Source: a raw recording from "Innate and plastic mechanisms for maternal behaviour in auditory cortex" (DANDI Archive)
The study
Pups away from the nest emit ultrasonic distress calls, and virgin females can learn to retrieve them while co-housed with a mother and litter. The authors imaged calcium in excitatory or inhibitory auditory cortex neurons of female mice during pure tones, recorded pup calls and calls morphed faster or slower, to ask how much call sensitivity is innate and how pup experience and oxytocin shape it.

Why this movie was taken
It is one of many recordings following mice before and during co-housing. This C57BL/6 virgin was tested for retrieval every 12 hours and is shown 24 h after she first retrieved. One grey panel shows excitatory neurons in vivo; a cell brightens as calcium rises with firing. The indicator is not named. Prototypical calls (the most common interval between syllables) and non-prototypical calls were played; the session label lists j1a, j8a and j3a (j8a prototypical), but sound times are not stored. The clip is a 59.14 s excerpt (232 frames, about 3.9 per second; raw frames 846-1079 of 1220), with a 3-frame (0.8 s) running mean and light smoothing, so fast events are blurred. No motion or bleaching correction; fixed contrast; scale not recorded; orientation may be rotated or mirrored. It was not chosen for its content and may be uneventful.

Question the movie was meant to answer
Which excitatory neurons, if any, change in calcium while pup calls are played at this stage, and when?

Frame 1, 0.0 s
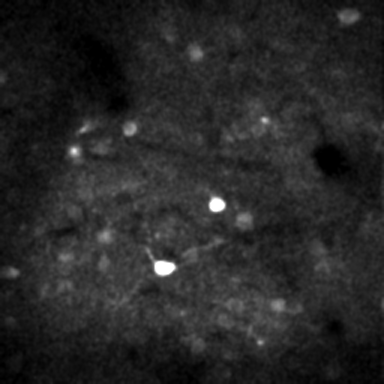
The tissue is auditory cortex of a virgin female, a day after she first retrieved a pup, and its excitatory neurons are the cells that turn sound into spikes. When such a neuron fires, voltage-gated channels admit calcium, the indicator binds it, and the soma brightens, then dims over roughly a second or more as calcium is cleared. Pup calls reach these cells through thalamic and local cortical input, while inhibitory neurons, unseen here, restrain them. Work elsewhere shows sparse responses in upper cortical layers, so most cells may stay quiet even to a call that matters. The experiment asks which neurons respond to prototypical or altered call timing.

At the start most somata sit faintly above a diffuse haze of neurites, consistent with low calcium. A few have dim centres, as expected when indicator stays out of the nucleus. Two somata saturate the display, one with fine dendrites extending from it; they could be firing strongly, but heavy indicator expression or poor calcium control in an unhealthy cell is equally possible, and saturation would hide further rises. The unlabelled dark patches are probably blood vessels. One frame cannot separate activity from expression, so this is only the baseline.

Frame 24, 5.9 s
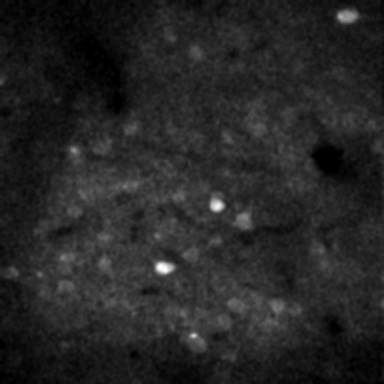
The two brightest neurons are recovering from earlier firing: calcium is being pumped out and re-stored faster than new spikes bring it in. The lower cell's dendrites fade almost to background within about 2 s, while both somata take the full 6 s to come down and are still bright. Thin dendrites have more membrane per volume, so they probably clear calcium sooner. The lower soma stays at the display ceiling until about 5 s and its near dendrite brightens again slightly at 4–5 s, so some firing probably continues there. The somata's brightness at the start was therefore at least partly activity, which weakens the idea of a fixed high level from heavy expression or ill health.

Other cells act at different times. A branched, dark-centred profile near the round vessel lights up at about 2 s, with a slight lift in the neuropil haze, and fades. The neuron at the far upper edge fires a burst: it rises from about 2.6 s, peaks near 4.1 s, and by 5.9 s has lost roughly half of that rise. Around 4.6–4.9 s a soma just left of the upper bright neuron flashes with its fine neurite, and a compact spot at the upper left brightens too. A small spot beside the lowest soma appears by 5.6 s. This mostly staggered, sparse firing could be call-evoked or spontaneous; without sound times it cannot be assigned.

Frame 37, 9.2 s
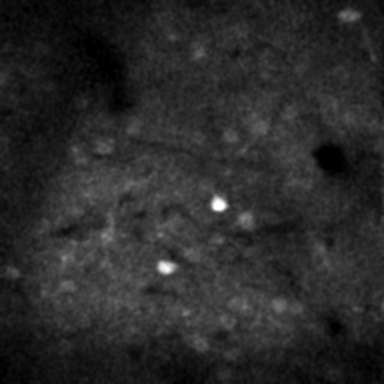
The upper of the two bright neurons fires again. Its calcium keeps falling until about 7.7 s, then almost doubles, mostly within the next 0.8 s, and levels off near 9.0 s, so renewed spiking is now bringing calcium in faster than it is cleared. The lower bright neuron behaves differently: it rebounds briefly around 7.2 s, probably a smaller burst, then dims as the upper one climbs, so the pair are not locked together. The tissue begins to slide sideways around 8 s, and a focus change could add to the upper cell's rise, but the opposite course of the lower cell argues against that as the main cause.

The far-upper-edge neuron is recovering, dimming steadily. A thin neurite beside it appears from 8.2 s, peaks near 8.7 s and fades; because that soma is dimming, the neurite may belong to another cell, or the movement may have brought it into focus. The bright spot on the lowest soma clears by 7.7 s, and a neurite and adjoining soma on the left brighten at 9.2 s.

The neuropil haze, at its lowest near 7 s, rises by more than a tenth across the tissue by 9.2 s. Haze sums the processes of many neurons and can be more reliably driven than single somata, at least in visual cortex [PMC5519560]. Widespread shared input or arousal is therefore possible, although movement overlaps it, and no sound can be assigned.

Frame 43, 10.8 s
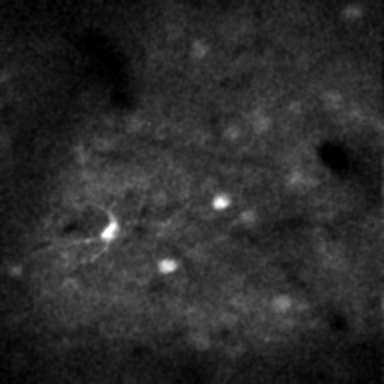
The excitatory neuron on the left, beside the dark elongated gap, is firing a sustained burst. Its soma and upper process brighten gradually from 9.2 s, fine dendrites on the far side stand out by about 10.0 s, and the soma saturates at 10.8 s. A climb lasting 1.5 s points to repeated spikes adding calcium faster than it is cleared, rather than one spike. Spikes travelling back into the dendrites probably open calcium channels there, though synaptic input could contribute, and the averaging cannot show which compartment led. The tissue has been drifting sideways since about 8 s and moves fastest from about 10.3 to 11 s, so a focus change may exaggerate the last jump in the soma, but more than half of the rise precedes that fast phase.

The other active neurons do not join in. The upper bright cell stops climbing and dims, the lower one sags and recovers only a little, and the far-upper-edge cell keeps recovering. A faint branched neurite between the left and upper cells shows briefly around 10.0–10.5 s; its parent cell is unclear. The neuropil haze stays raised, so shared input may continue in the background, but strong firing remains sparse and a pup call cannot be identified as the trigger.

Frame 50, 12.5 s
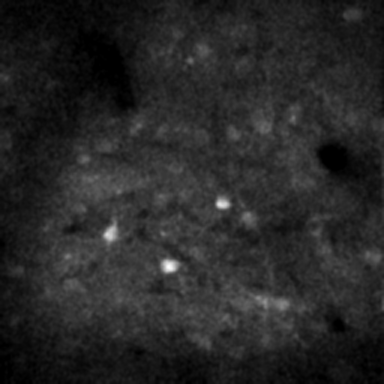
The left neuron's burst has ended or slowed, and calcium clearance now dominates. Its soma stays saturated until about 11.3 s, then dims, and its fine dendrites are nearly gone by 11.8 s, ahead of the soma as in the lower cell earlier. The steepest drop comes while the tissue is at its greatest displacement, when a dark, vessel-like line appears by the lower cell, so the true decay is probably slower.

The lower bright neuron probably fires again as the left one recovers. Its soma brightens from 10.8 s, peaks around 11.5–12.0 s with a short process visible, then begins to dim. That rise starts as the tissue moves fastest, so refocusing may contribute, but the process and the steady dimming of the upper cell favour firing. The three most active neurons still peak at different times.

Several profiles emerge in this displaced plane: a ring-like soma below the round vessel shows briefly near 11.5 s, a soma at the right edge appears from about 11 s, and from about 12.0 s a neurite beside the soma at lower right brightens and stays bright to 12.5 s. Their appearance together during the movement makes a change of plane as likely as new activity. Nothing here marks a shared response to a call.

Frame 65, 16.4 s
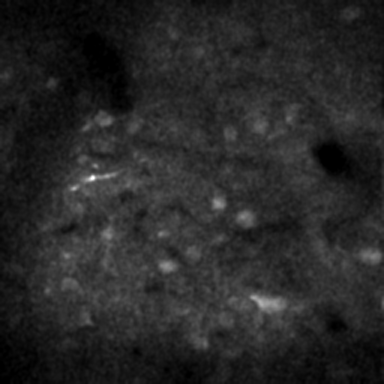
Activity seems to move to a different set of cells as the three earlier firing neurons recover, although the tissue is still displaced and part of the change is a change of plane. The left neuron loses most of its calcium signal by 13.8 s, while the upper and lower bright ones dim through 16.4 s, with no clear new burst to oppose clearance. These falls in neurons that remain recognisable are the firmest part of the change.

The lower-right neuron's soma and tapering process brighten from about 13.8 s and stay bright to 16.4 s, and the soma at the right edge rises again at the same moment. Both brighten as the tissue swings partway back, and both persist while it remains displaced, so their persistence alone does not separate firing from a new plane.

Between 15.1 and 15.9 s, a previously dim soma below the elongated vessel lights up with a thin process, then holds at a moderate level. A neurite segment farther down starts about half a second later and keeps brightening to 16.4 s, strongest at one spot. It may be a dendrite of an out-of-plane neuron, filled by back-propagating spikes or a local dendritic calcium event; an axon is also possible. The close onsets could reflect common input, but renewed sideways movement near 16 s could contribute, and no call can be assigned.

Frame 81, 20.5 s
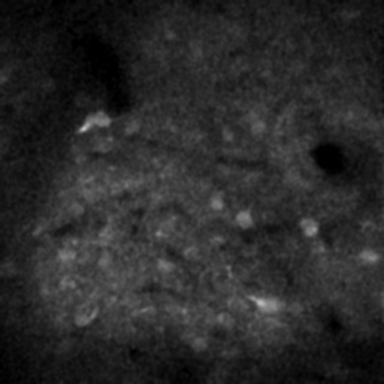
A new excitatory neuron, below the round vessel, fires a sustained burst. Its soma is barely visible at 17.2 s, emerges by 17.7 s, is brightest around 19.2–19.5 s, and has begun to dim by 20.5 s. The climb of well over a second, in two steps, suggests repeated spikes adding calcium faster than it is cleared. Its bright rim and dark centre fit indicator kept out of the nucleus. The tissue is still displaced and shifting slightly, but the rise is slower than those shifts and far larger than the change in neighbouring cells.

A lower-left soma brightens at about 16.6–16.9 s, flashes more strongly at 18.4 s and has lost almost half of that signal by 19.2 s, perhaps two short bursts, though movement could have brought it into focus. The neurite that peaked at 16.4 s fades almost to background by 19.2 s. The soma below the elongated vessel and its process brighten by 17.4–17.7 s, then climb again to their strongest at about 20 s. That cell therefore follows a different course from the neurite, weakening the common-input idea. The lower-right neuron remains high. Strong firing stays sparse and staggered, with no identifiable call response.

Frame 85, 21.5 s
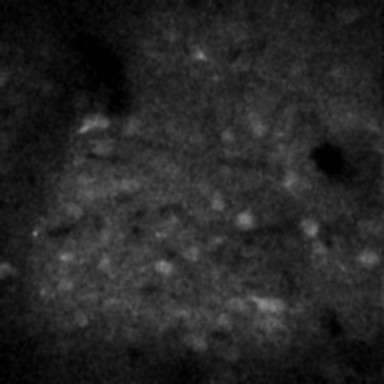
The tissue slides back toward its early position over this second and probably moves in depth too, so most of the apparent change reflects which cells are in focus rather than firing. The ring-like soma at lower left loses its rim between 20.7 and 21.2 s, fine neurites blur, one vessel-like dark line fades and another sharpens beside the upper bright neuron's close neighbour. Calcium clearance alone would not alter vessels and cells together.

The best candidate for new activity is a small, angular profile in the upper cortex on view: it is absent at 20.5 s, faint by 21.0 s and brightest at 21.5 s. It may be a soma or dendrite filling with calcium, but its onset coincides with the movement. The same caution applies to the profile beside the round vessel, the soma at the left edge and the modest brightening of the lower bright neuron.

The lower-right neuron and the soma below the elongated vessel both dim, probably through clearance plus defocus. The neuron below the round vessel stays visible, without a new burst. The haze falls by several per cent, so nothing suggests a population-wide call response.

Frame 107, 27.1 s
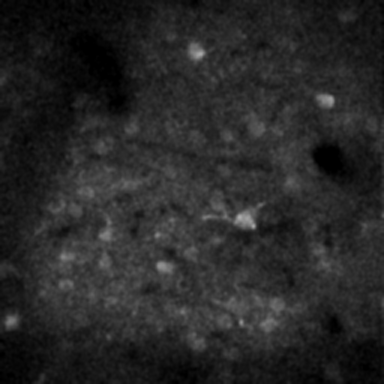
Excitatory neurons take turns in strong bursts. The lower bright neuron, which had almost returned to background, fires again: its soma starts up at about 22.3 s, saturates briefly near 22.8–23.0 s, then loses most of the signal by 27.1 s as calcium clears. A soma above the round vessel, not evident at 24.3 s, is saturated at 25.3–25.6 s and dimming by 27.1 s; its abrupt onset without a comparable change in its surroundings favours firing over movement. A soma at the far lower left emerges from about 22.5 s, peaks near 25 s and stays visible.

The upper bright neuron's close neighbour, quiet until now, becomes active: its soma brightens modestly and a leftward dendrite shows by 24.3 s, both weaken by 26.1–26.6 s, then soma and two processes stand out at 27.1 s. Back-propagating spikes could load them with calcium, though refocusing may contribute, since different processes show at different times. The upper bright neuron itself stays close to background.

The angular profile fades by 24.3–25.3 s, then rises from 26.9 s, in step with that neighbour, to appear as a rounded soma at 27.1 s. It is therefore probably a cell body, and the matching onset allows shared input. At lower right a thin neurite with a bright spot at its base flashes near 26.6 s. The lower-right neuron and the neuron below the round vessel fade. These mostly separate onsets do not identify a shared call response.

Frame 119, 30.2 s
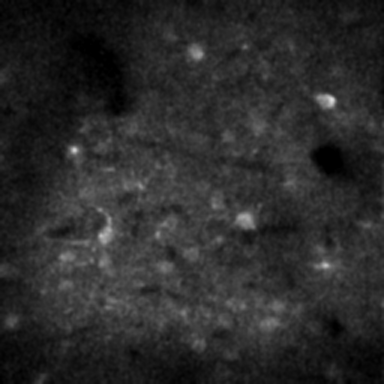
The left neuron beside the dark gap begins another burst, and a widespread rise of neuropil calcium goes with it. Its soma brightens slowly through 28.7–29.4 s and then faster to 30.2 s; its curved upper process shows at 28.7 s, weakens at 29.2 s and is clearest at 30.2 s, when fine neurites along the gap become clearer. The same arrangement of soma and processes lit up in the 9–11 s burst, so these neurites probably belong to this cell, filled by back-propagating spikes or synaptic input.

The upper bright neuron's neighbour is recovering: its dendrites persist to 29.2 s and are nearly gone by 30.2 s, ahead of its soma, again fitting faster clearance in thin processes. The rounded upper soma and the lower bright neuron also dim.

A compact spot at the upper left emerges at 29.7 s and is bright at 30.2 s; a profile with short processes, below the round vessel, also intensifies, and the soma above that vessel brightens again. The haze rises by close to a tenth across the tissue between about 29 and 30.2 s, with no sideways movement to match. Together these late rises make shared input to the area more likely than a plane shift, though a change in depth is not excluded. The source could be sound or internal state, and no call can be assigned.

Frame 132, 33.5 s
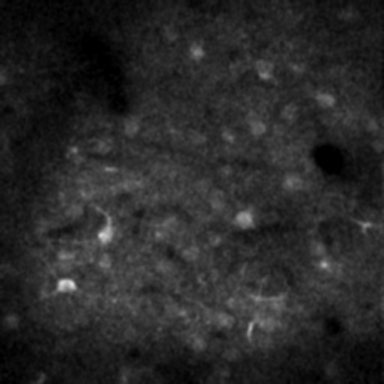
A previously quiet excitatory neuron at lower left fires strongly. Its soma is a dim ring at 32.5 s, near saturation by 33.0 s with thin processes on either side, and still bright at 33.5 s. Nearby cells barely change, so a burst of spikes admitting calcium is more likely than refocusing.

A short neurite near the bottom of the cortex on view and a branched process at the right edge also brighten by 33.0 s, followed by a horizontal neurite nearby at 33.5 s. The right-edge process begins slightly earlier, at about 32.5 s. This loose clustering could reflect shared input, perhaps a call, but chance or a slight plane shift could also produce it.

The left neuron's fine neurites fade by 31.7 s while its soma stays bright, and its upper process dims, then strengthens by 33.5 s, suggesting some continued firing. The soma above the round vessel steadily clears calcium, and the compact upper-left spot fades by about 31.2 s. Most cells still do not join in.

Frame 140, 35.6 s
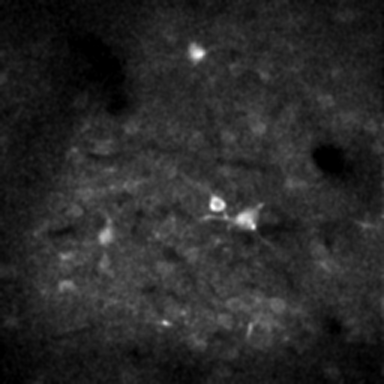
Two excitatory neurons well apart in the cortex begin firing almost together. The upper bright neuron, whose calcium had fallen to little above background, is a faint ring through 34.8 s, then a bright, dark-centred one at 35.3 s and brighter still at 35.6 s. Its early brightness was thus not a fixed level. A soma in the upper cortex dims until about 34.6 s, then climbs to near saturation over the same second. Their surroundings barely change, so spikes admitting calcium explain this better than refocusing. A small spot near the bottom, probably neurite, rises alongside from about 34.8 s. Shared input, perhaps a call, is possible, but chance coincidence is not excluded.

The upper bright neuron's close neighbour leads by about 1 s: its soma brightens from 34.0 s, and dendrites on both sides appear by 34.3 s and persist. Other cells dim, a vessel-like line sharpens and the tissue moves slightly then, so refocusing may add to that onset. The lower-left neuron clears calcium after its burst, and the left neuron and the right-edge process also fade. The lower bright neuron stays near background.

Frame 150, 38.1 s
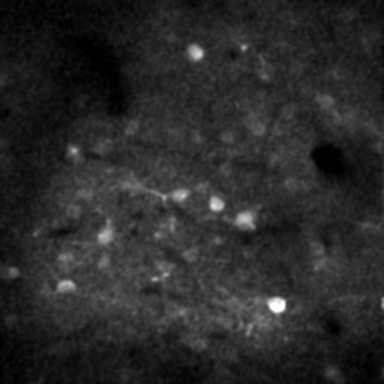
Several separate excitatory neurons become active within about a second, the broadest clustering so far. A faint soma at lower right, next to the tapering cell active before 21 s, starts loading calcium by 37.4 s and saturates at 38.1 s, an accelerating rise that suggests a burst of spikes. The soma just left of the upper bright neuron, which flashed near 4.9 s, is barely visible at 37.6 s, then bright at 38.1 s with a dendrite extending away; back-propagating spikes could fill it. The dome-shaped lower-left soma, one at the far left edge, one at the right edge and a small process in the upper cortex also brighten by 38.1 s. Shared input, perhaps a call, is plausible. There is no sideways movement to match; a small change in depth could exaggerate the late rises, but the lower-right onset comes earlier.

The upper bright neuron peaks around 36.1–36.4 s, as does the upper-cortex soma, and both then clear calcium. The close neighbour's dendrites fade before its soma. The compact upper-left spot reappears from 36.6–36.9 s.

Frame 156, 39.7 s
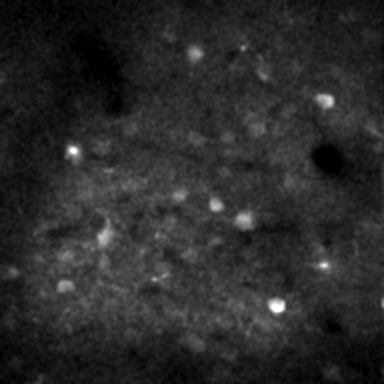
A second, broader group of excitatory neurons and neurites begins to load calcium as the cluster from near 38 s recovers. The soma above the round vessel starts another burst at about 38.7–38.9 s and is bright from 39.2 s. A small profile with short side processes, well below that vessel, rises from 38.9 s toward its peak at 39.7 s. The compact upper-left spot follows, saturating by 39.7 s, and about a dozen somata and neurites spread over the tissue start rising between 38.9 and 39.7 s. That is more than independent timing of each would usually give, and sideways movement is slight. Shared input to the area is therefore the better reading, though it could be sound-driven or internal; some refocusing may contribute, since neurites near the lower-right soma fade around 39 s, and no call can be assigned.

The soma just left of the upper bright neuron loses its dendrite's signal between 38.4 and 39.2 s and then dims more gradually itself. That order fits calcium clearing sooner from thin processes, and supports my reading of a real burst at 38.1 s rather than a plane shift alone. The dome-shaped lower-left soma also declines after 38.7 s, whereas the lower-right soma stays saturated, hiding any further change.

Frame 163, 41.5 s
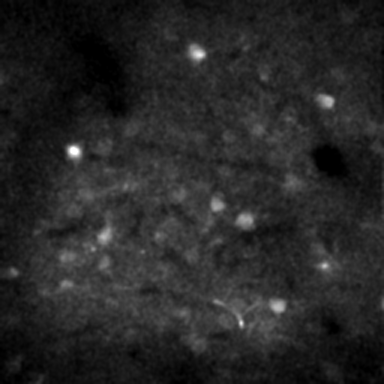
Widespread activity peaks and subsides, and a forked neurite then lights up alone. The neuropil haze reaches its highest level of the movie so far near 40.2 s, most strongly around the left neuron, where fine bright points appear, and falls by 41.5 s. The left neuron's upper process and fine neurites brighten around 39.9–40.5 s, then fade ahead of its soma, suggesting a brief burst during this rise. With little sideways movement, shared input is likely, though a change in depth cannot be excluded.

Beside the lower-right soma, a forked neurite loads with calcium, probably the dendrite of an excitatory neuron whose cell body lies outside the plane. One arm and a bright spot at the fork's base appear by 41.0 s, and the second arm becomes clear by 41.2–41.5 s. The same spot and arm flashed near 26.6 s. The spot may be the parent trunk passing through the plane, and back-propagating spikes or a local dendritic event could fill both arms. The neighbouring soma dims from saturation over the same period, so it is an unlikely source.

The upper-cortex soma rises from about 40.7 s to 41.5 s as the one above the round vessel clears calcium after peaking near 40.4 s. The compact upper-left spot stays saturated and looks broader and rounder, so it is probably a soma. No call can be assigned.

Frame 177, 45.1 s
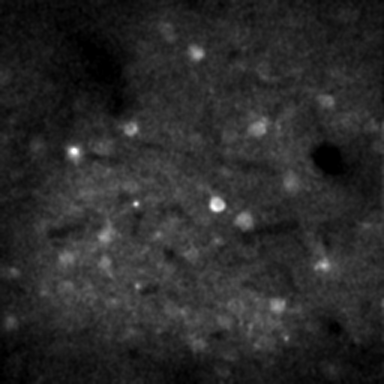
Two excitatory neurons fire in turn. The soma just below the elongated vessel, a neighbour of the one active near 16–20 s rather than the same cell, is almost invisible at 42.8 s. It is a bright ring at 43.3 s, strongest at 43.8 s, and has lost over half of the rise by 45.1 s. That fast rise and slower fall fit a short burst of spikes followed by calcium clearance, with indicator kept out of the nucleus. The upper bright neuron stays moderate through 44.5 s, then brightens sharply to near saturation by 45.1 s while its close neighbour barely changes, so a new burst is likely.

A central soma left of the round vessel also starts to brighten then, as does a dim soma near the left edge, and the neuropil haze rises to a local peak near 45 s, so shared input may be involved. There is little sideways movement, but vessel-like lines sharpen from about 44.5 s, so a change in depth may contribute, especially to tiny bright spots, probably neurite, that appear at that time.

The forked neurite loses its arms by 42.8 s, its base last, consistent with clearance from thin branches. The lower-right soma and the soma above the round vessel also recover. No call can be assigned.

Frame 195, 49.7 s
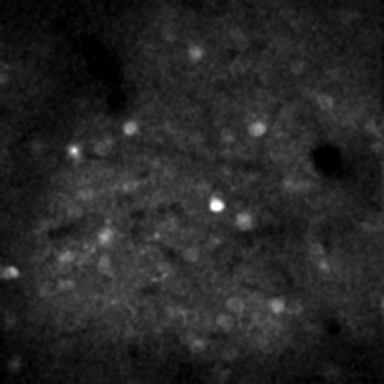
Three separate excitatory neurons fire within about a second. The upper bright neuron keeps climbing and is fully saturated by 45.8 s; the 45.1 s frame caught its rise, with a dimmer interior still visible. Its process, probably a dendrite loaded by back-propagating spikes, is clearest at 45.8 s and gone by 48.9 s, while the soma remains saturated, again consistent with faster clearance in thin branches.

The soma below the elongated vessel fires again, and the central soma left of the round vessel also rises; both peak around 46.5–46.8 s and then clear calcium. A bright spot beside the central soma appears by 45.8 s, before the soma's own peak. It may be that cell's proximal dendrite, or a neurite of another cell.

The far-left soma follows, abruptly bright at 47.4 s and still so at 49.7 s. The upper bright neuron's close neighbour hardly changes, so a global plane shift is unlikely. Shared input is possible, but no call can be assigned.

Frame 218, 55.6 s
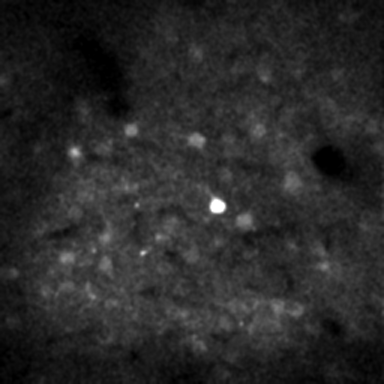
The soma just below the elongated vessel fires its strongest burst yet. Calcium starts up at about 50.4 s, reaches saturation within 1 s, peaks near 51.2 s, then falls through 55.6 s to slightly below its starting level, so clearance takes about four times as long as loading. The left neuron's upper process brightens with its soma only around 50.7 s, suggesting a brief burst, and the compact upper-left soma rises in the same second.

The upper bright neuron drops out of saturation by 52.7 s, then holds a moderate plateau at 53–54.5 s. It saturates again by 55.3–55.6 s with a thin process, probably a dendrite loaded by back-propagating spikes. A previously faint soma midway to the elongated vessel lights up in that same second, the one below and left of the round vessel emerges from about 54.0 s, and the neuropil haze rises across the tissue. Shared input is possible, but the tissue also moves slightly sideways at about 55 s and may contribute. The upper bright neuron's steady close neighbour argues against refocusing as the main cause. No call can be assigned.

A tiny spot, probably neurite, stays bright from 51.7 s onward. The far-left and central somata, active near 47 s, recover.

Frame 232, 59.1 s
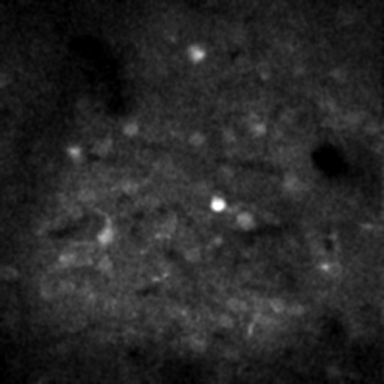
Excitatory neurons end the recording as they began, with strong firing in a sparse, shifting set. The widespread haze peaks near 56 s and then subsides. A soma in the upper cortex starts loading calcium by 57.3 s, is bright at 57.9–58.6 s and dims at 59.1 s, as expected of a short spike burst. The central soma left of the round vessel brightens more modestly at 57.3–57.9 s, then fades. The left neuron strengthens with its curved upper process, first near 56.3 s and again to 58.6–59.1 s, suggesting back-propagating spikes.

The upper bright neuron loses its process by about 57.3 s and slowly shrinks in apparent size while staying saturated, consistent with clearance. The soma midway to the elongated vessel has lost much of its signal by 56.8 s, so its burst was brief.

Neurites near the bottom and at the right edge light up at 56.1–56.8 s, and a short branched one at 58.6 s. The forked neurite's base and arm reappear among them near 56 s, its third clear flash, and the ring-like soma below the round vessel returns briefly near 57 s. Dark structures change nearby, so refocusing may contribute on that side. Overlapping onsets allow shared input, but without sound times no neuron here can be called call-responsive.

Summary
Excitatory neurons of the auditory cortex turn thalamic and local input into spikes. Spikes admit calcium, the indicator brightens, and the signal falls as calcium is cleared. Throughout, a small, changing set of neurons fired strongly while most somata stayed dim. The two somata saturated at the start behaved independently: the upper one fired again at about 9, 36, 45.8 and 55.6 s, the lower at 22.8 s and probably near 7 and 12 s. A close neighbour of the upper cell was active at 27–29 s and 34–37 s. The left neuron burst at 9–11 s, then stayed raised with several further peaks from 30 s onward. Dendrites usually dimmed before somata; a review likewise reports slower calcium decay in the larger cell body [PMC6664352].

Beneath this sparse firing, the neuropil haze rose and fell together across the tissue, most clearly near 9–11, 30, 33, 40 and 56 s. From about 8 to 21 s the tissue was also displaced, most at 10.5–13 s, so cells seen only then, such as the tapering lower-right neuron and the right-edge soma, may reflect a changed plane.

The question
The movie answers this partly: it shows which neurons change calcium and when, but not whether calls caused it. The best-supported changes are the upper bright neuron (36, 45.8, 55.6 s), the lower one (22.8 s), the left neuron (10.8, 31 s), the soma above the round vessel (25.5, 40.4 s), the dome-shaped lower-left soma (33, 38.7 s), the lower-right soma (38.1 s) and the soma below the elongated vessel (43.8, 46.5, 51.2 s). Onsets crowd most at 39–40 s, with a second group at 37–38 s; the first exceeds what independent timing would usually give, so it is the strongest candidate for shared input. Two other recordings from this mouse, one with pure tones instead of calls, show similar widespread haze fluctuations, so these are no signature of pup calls. Sound times are missing, so no cell can be called call-responsive or tied to prototypical calls.

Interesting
First, the original bright pair diverges. The upper soma fell close to background by 34.6 s and saturated again within about 1.5 s, whereas the lower, after its 22.8 s burst, faded and showed no strong burst for the rest of the clip. Strong, intermittent firing fits better than fixed overexpression, fairly surely for the upper cell; depth drift could still hide the lower one. Motion-corrected volume imaging with targeted recording would test it.

Second, neurites light up without an identifiable active soma: a straight segment at 16.4 s, and a fork that flashes in the same place near 26.6, 41.5 and 56 s. They could be local dendritic calcium events or branches of out-of-plane bursting cells. I am sure they brightened, unsure of the source, especially given the movement at 16.4 s. The fork's main flashes are about 15 s apart, but three events, with a faint extra one near 38.7 s, cannot establish a rhythm. Sparse labelling with simultaneous soma and dendrite imaging would separate the sources.

Third, the haze moves as one over the whole view while somata fire in small groups. In visual cortex, neuropil follows stimuli more reliably than nearby somata but also fluctuates coherently without them [PMC5519560]. Here it might report sound, arousal or small depth changes; confidence is low. Aligning the whole recording to sound times, and comparing it with silent periods, would tell.

